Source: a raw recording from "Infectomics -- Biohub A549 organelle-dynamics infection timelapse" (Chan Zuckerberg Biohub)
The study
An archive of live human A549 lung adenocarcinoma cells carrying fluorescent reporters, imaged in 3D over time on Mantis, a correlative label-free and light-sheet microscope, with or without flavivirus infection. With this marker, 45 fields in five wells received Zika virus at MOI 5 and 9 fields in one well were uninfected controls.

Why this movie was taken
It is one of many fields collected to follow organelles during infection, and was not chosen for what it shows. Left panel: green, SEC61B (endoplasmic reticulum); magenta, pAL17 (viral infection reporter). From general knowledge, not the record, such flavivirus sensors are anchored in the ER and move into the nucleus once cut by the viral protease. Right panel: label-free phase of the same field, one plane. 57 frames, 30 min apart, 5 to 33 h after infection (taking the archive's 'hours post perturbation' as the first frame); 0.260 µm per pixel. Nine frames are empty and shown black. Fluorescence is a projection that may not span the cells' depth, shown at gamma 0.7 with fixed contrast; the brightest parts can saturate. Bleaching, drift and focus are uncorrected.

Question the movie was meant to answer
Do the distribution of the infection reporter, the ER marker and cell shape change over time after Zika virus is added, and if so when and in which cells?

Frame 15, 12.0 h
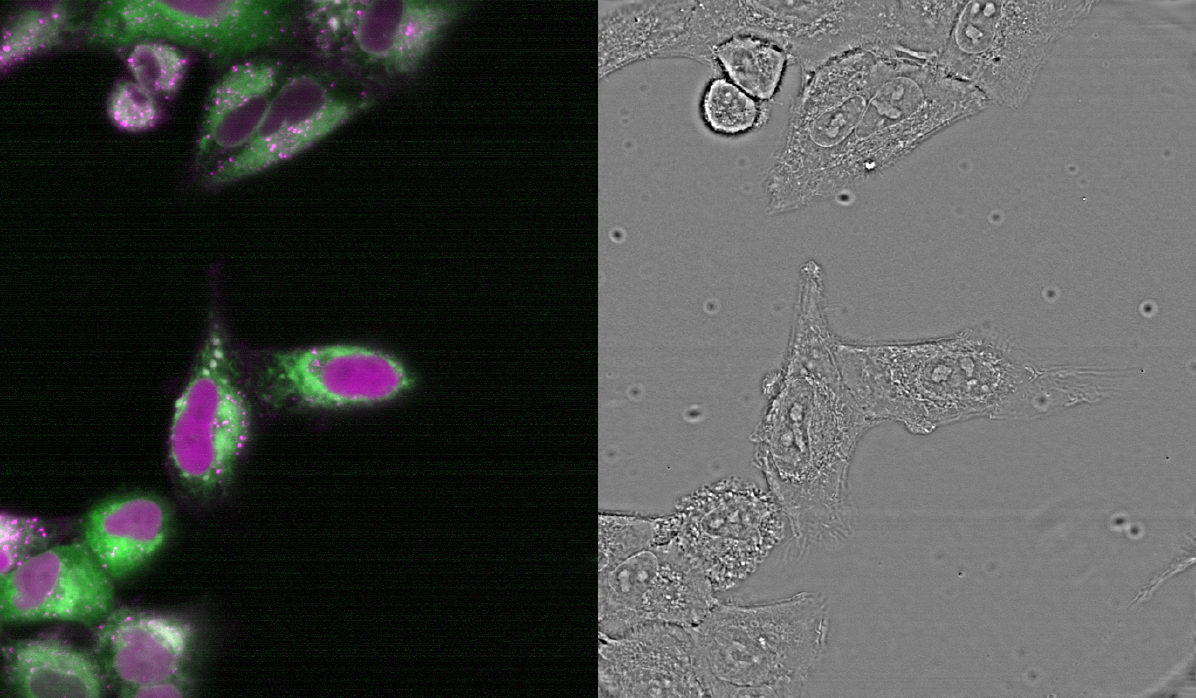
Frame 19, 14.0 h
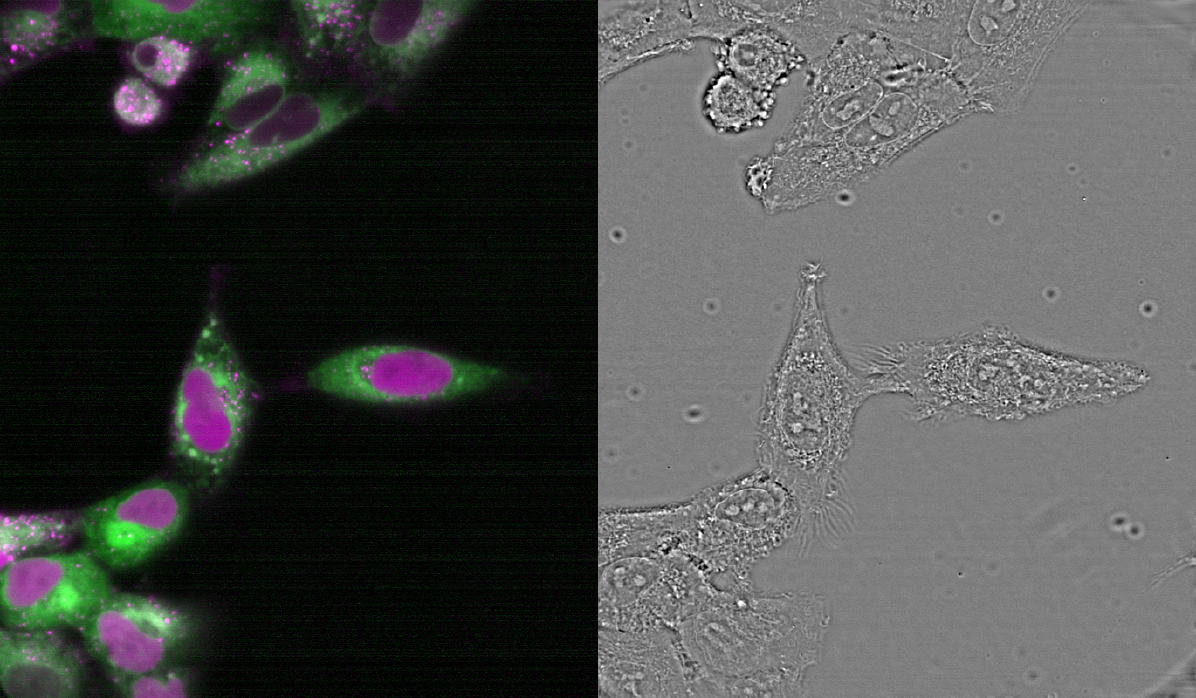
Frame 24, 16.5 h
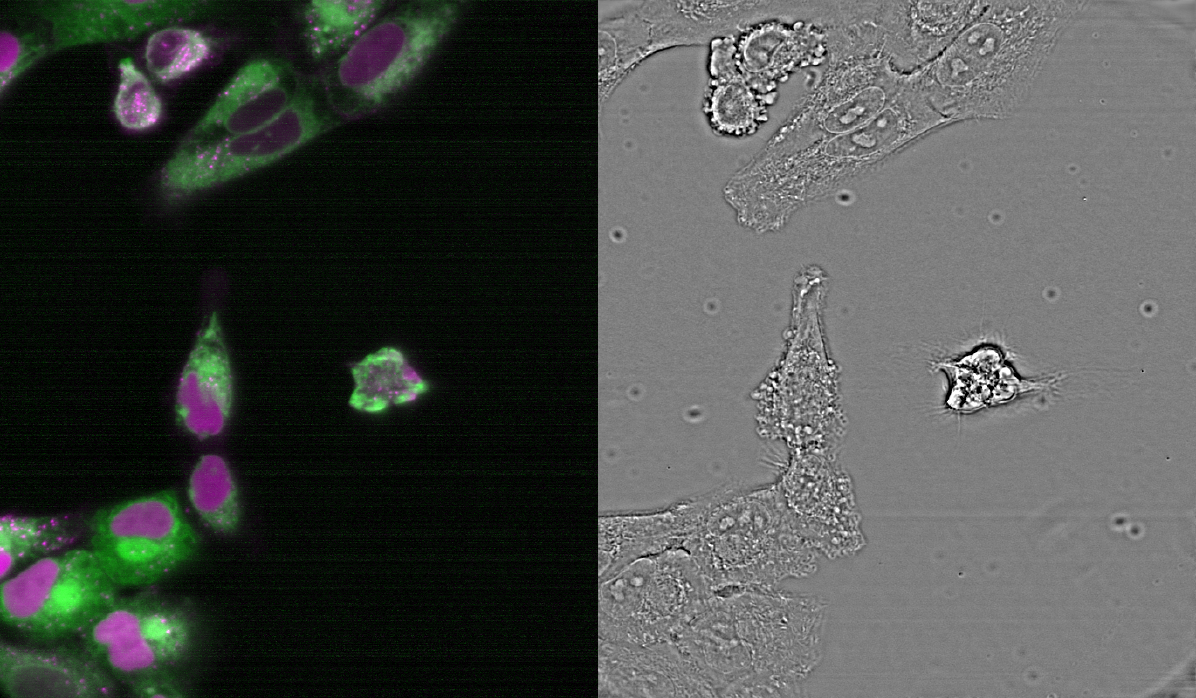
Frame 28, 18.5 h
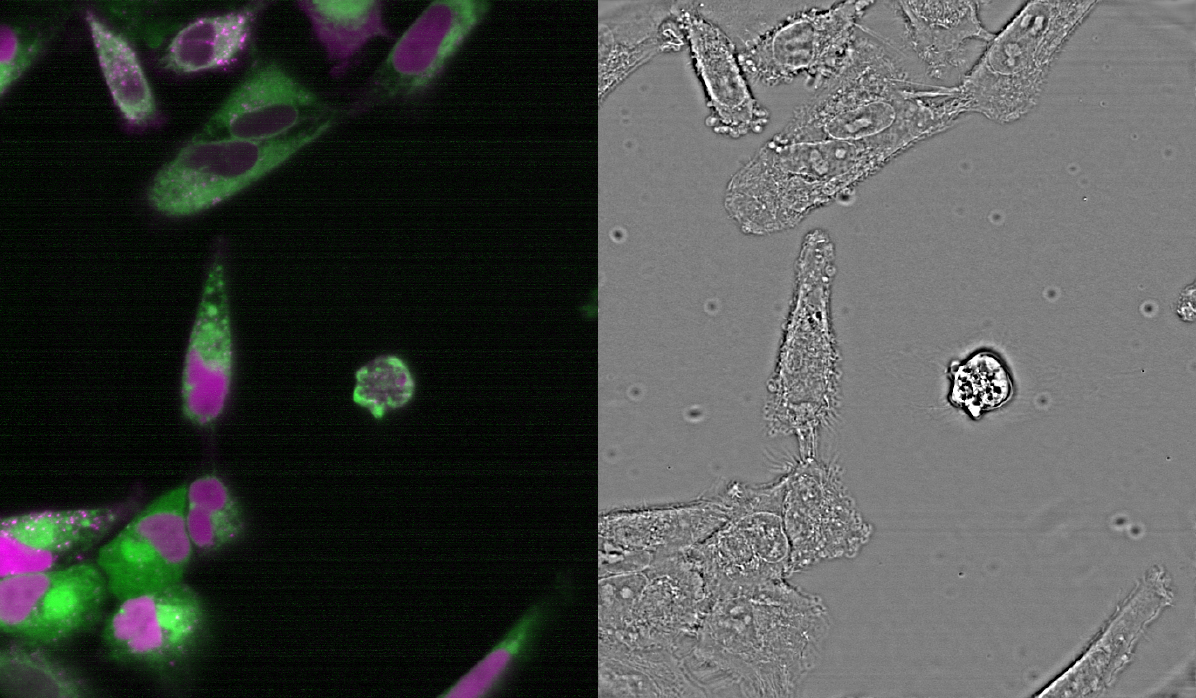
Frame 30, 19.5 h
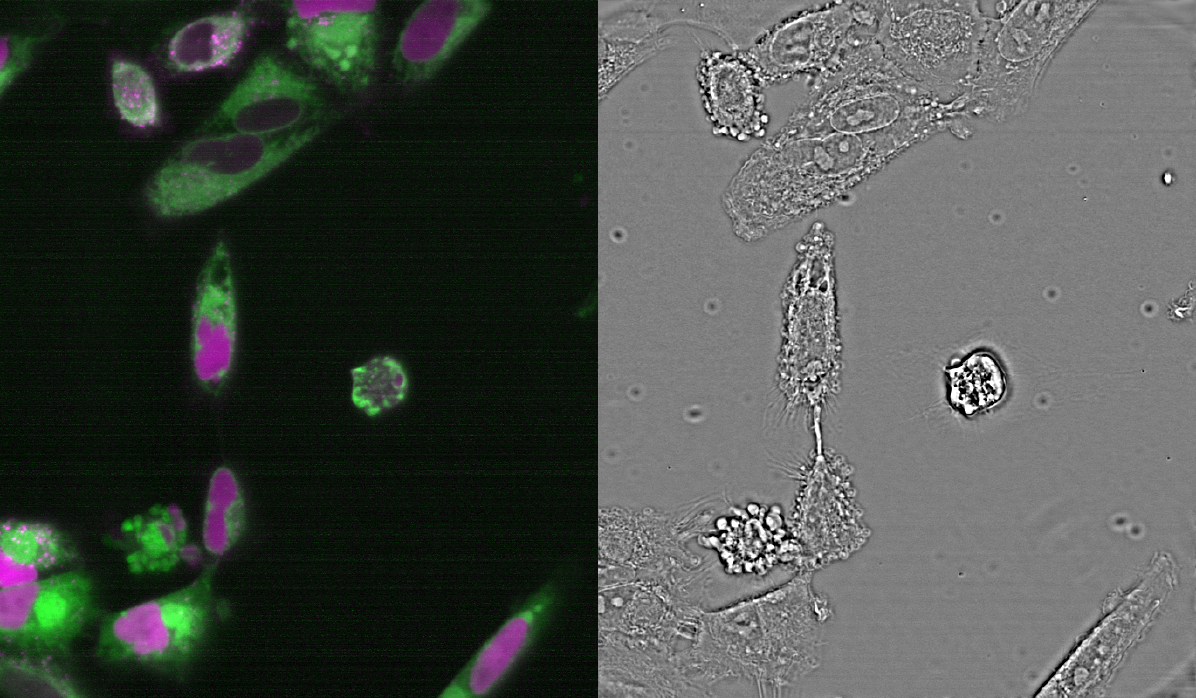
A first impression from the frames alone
SEC61B loses its reticular texture and becomes smooth and cell-filling shortly before abrupt collapse. Seen: the spindle cell's granular, reticular SEC61B at 12 h looks smoother at 13-14 h and almost homogeneous at 14.5 h, one frame before collapse. The clump-bearing neighbour's cytoplasm likewise becomes smooth out to its flat margins from 17 h, around its persisting mass, and it collapses at 19.5 h. This texture change is separate from the dense masses in the notes and also occurs in the spindle cell, which had no clear lasting mass. Inference: the ER may fragment below resolution or convert to sheets, or the tagged SEC61B may be released into the cytosol. The surviving dense-mass cell also looks smooth late on, so the change may mark late infection rather than commitment to death.

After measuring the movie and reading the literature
ER marker smooths in some infected cells
In 3 of 10 Zika-infected cells seen to collapse, the net-like signal of an endoplasmic reticulum marker looked smooth beforehand (clear by number in only one), while 2 of the 10 kept their texture, 5 could not be judged and smooth cells also survived, so smoothing does not foretell death.

What is untested comes first: these are projections, without raw slices, a luminal marker or photobleaching, so I cannot say whether the ER became vesicles, sheets or a dense mesh, or whether the tagged protein came off it. The projection itself could produce a smooth look by stacking or blurring an intact network.

The first reader saw the ER marker turn smooth in two infected cells before collapse. In the spindle cell this is real as an image change. From 10.5 to 12 h the cytoplasm is lumpy (texture 0.15-0.22); from 13 to 14.5 h it is an even, cell-filling field (0.06-0.11); at 15 h the cell is a blebbing ball. The first circle touches gaps near the cell edge and exaggerates the start. Reporter dots in the same cytoplasm remain sharp at 13-14 h and the neighbour shows no fall, which argues against field-wide defocus but not against a change in thickness. In the clump cell the fall is small (0.07-0.09 to 0.04-0.06) and has no usable focus control, although it looks even to its flat edges.

Death is not predicted. Of 10 collapses examined in infected fields, 3 looked smooth first, 2 kept granular or fibrous ER until within about an hour, and 5 were unclear. Three cells that looked smooth at some time stayed intact: the mass-bearing neighbour, a giant cell in another well, and a cell in the same field without strong nuclear reporter. The last dipped from 0.085-0.12 to 0.047 and recovered, as large a change as the clump cell's, so smoothing is not shown to depend on late infection. The giant cell's and neighbour's readings also wander. Uninfected tiles overlap infected ones.

Soluble marker is not favoured, because the spindle nucleus stays at 0.13-0.15 of cytoplasm at 13-14.5 h. My earlier-frame nuclear positions were misplaced, so there is no before-after comparison, and slow entry is not excluded.

The nearest paper opened shows live Zika-driven gathering of ER into perinuclear compartments (PMC10754076); a lethal complex strips and vesiculates ER in A549 cells (PMC11938384). What remains new is narrow: a within-hours loss of visible ER texture, clear in one cell, of unknown cause. I rate it a possible further instance of known ER remodelling, of low interest until raw slices are examined.

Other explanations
(a) Projection, thickness or position of an intact network as the whole explanation, about 0.35. For: single projection of unknown depth, shape changes, a surviving cell without strong nuclear reporter shows a similar dip, and control tiles overlap (fraction below 0.055: controls 0.02-0.13, infected 0.00-0.27; medians 0.070-0.093 and 0.069-0.099). Against, spindle only: sharp reporter puncta, a neighbour without the fall, similar footprint at f13 and f17-19 (799-863 um2).
(b) SEC61B or its tag released to the cytosol, about 0.12. For: even filling. Against: dark spindle nucleus at f17-20 (0.13-0.15). Not excluded, because the tag and its size are not given. The clump cell's nucleus/cytoplasm is 0.35-0.48, with 0.73 at f28 (probably a misplaced circle), and gives no trend.
(c) Field-wide defocus, bleaching or splice, about 0.05 for the spindle; not tested by reporter puncta in the clump cell.
(d) A step that commits cells to death, about 0.03: 2 of 10 collapses lacked it and 3 smooth cells survived the period watched.

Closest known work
Nearest opened: PMC10754076 (passages only): live super-resolution of Zika-infected cells shows ER clusters from perinuclear and peripheral ER converging on a perinuclear compartment holding about 50% of cell ER. Same: Zika reorganises ER into masses. Differs: passages read do not describe smoothing of the remaining ER or alignment to death. Left as new: only a within-cell texture loss, clear in one cell, of untested cause.
PMC9640912 (opened, passages): ER marker plus protease reporter in dengue-infected cells; nuclear reporter from about 8 h and rising perinuclear ER intensity; no texture or death alignment in passages read.
PMC11938384 (opened, passages): a lethal peptide-lipid complex causes peripheral ER loss within 10 min and vesicles by 60 min in A549 cells. Same: ER structure lost in dying A549. Differs: drug, ER retracts from the periphery rather than filling the cell.
PMC7708840 (abstract only): Zika makes dense tubular matrices in the central ER.

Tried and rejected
Automatic segmentation: cells merge, spindle lost at f14-16, and nucleus masks wrong before f17. Tile statistics: no infected-control difference in medians; selection favours even tissue. Rim/cytoplasm and nucleus/cytoplasm as tests of soluble marker: no trend in the clump cell, and the early spindle centres were misplaced, so no before-after comparison exists. Reporter puncta as focus control in the clump cell: red too dim. Five collapses could not be classed. Needed but not possible here: raw slices, photobleaching or permeabilisation, luminal marker, deaths in uninfected cells. A blinded, exhaustive death-aligned count was possible in principle but was not done within the call limit.

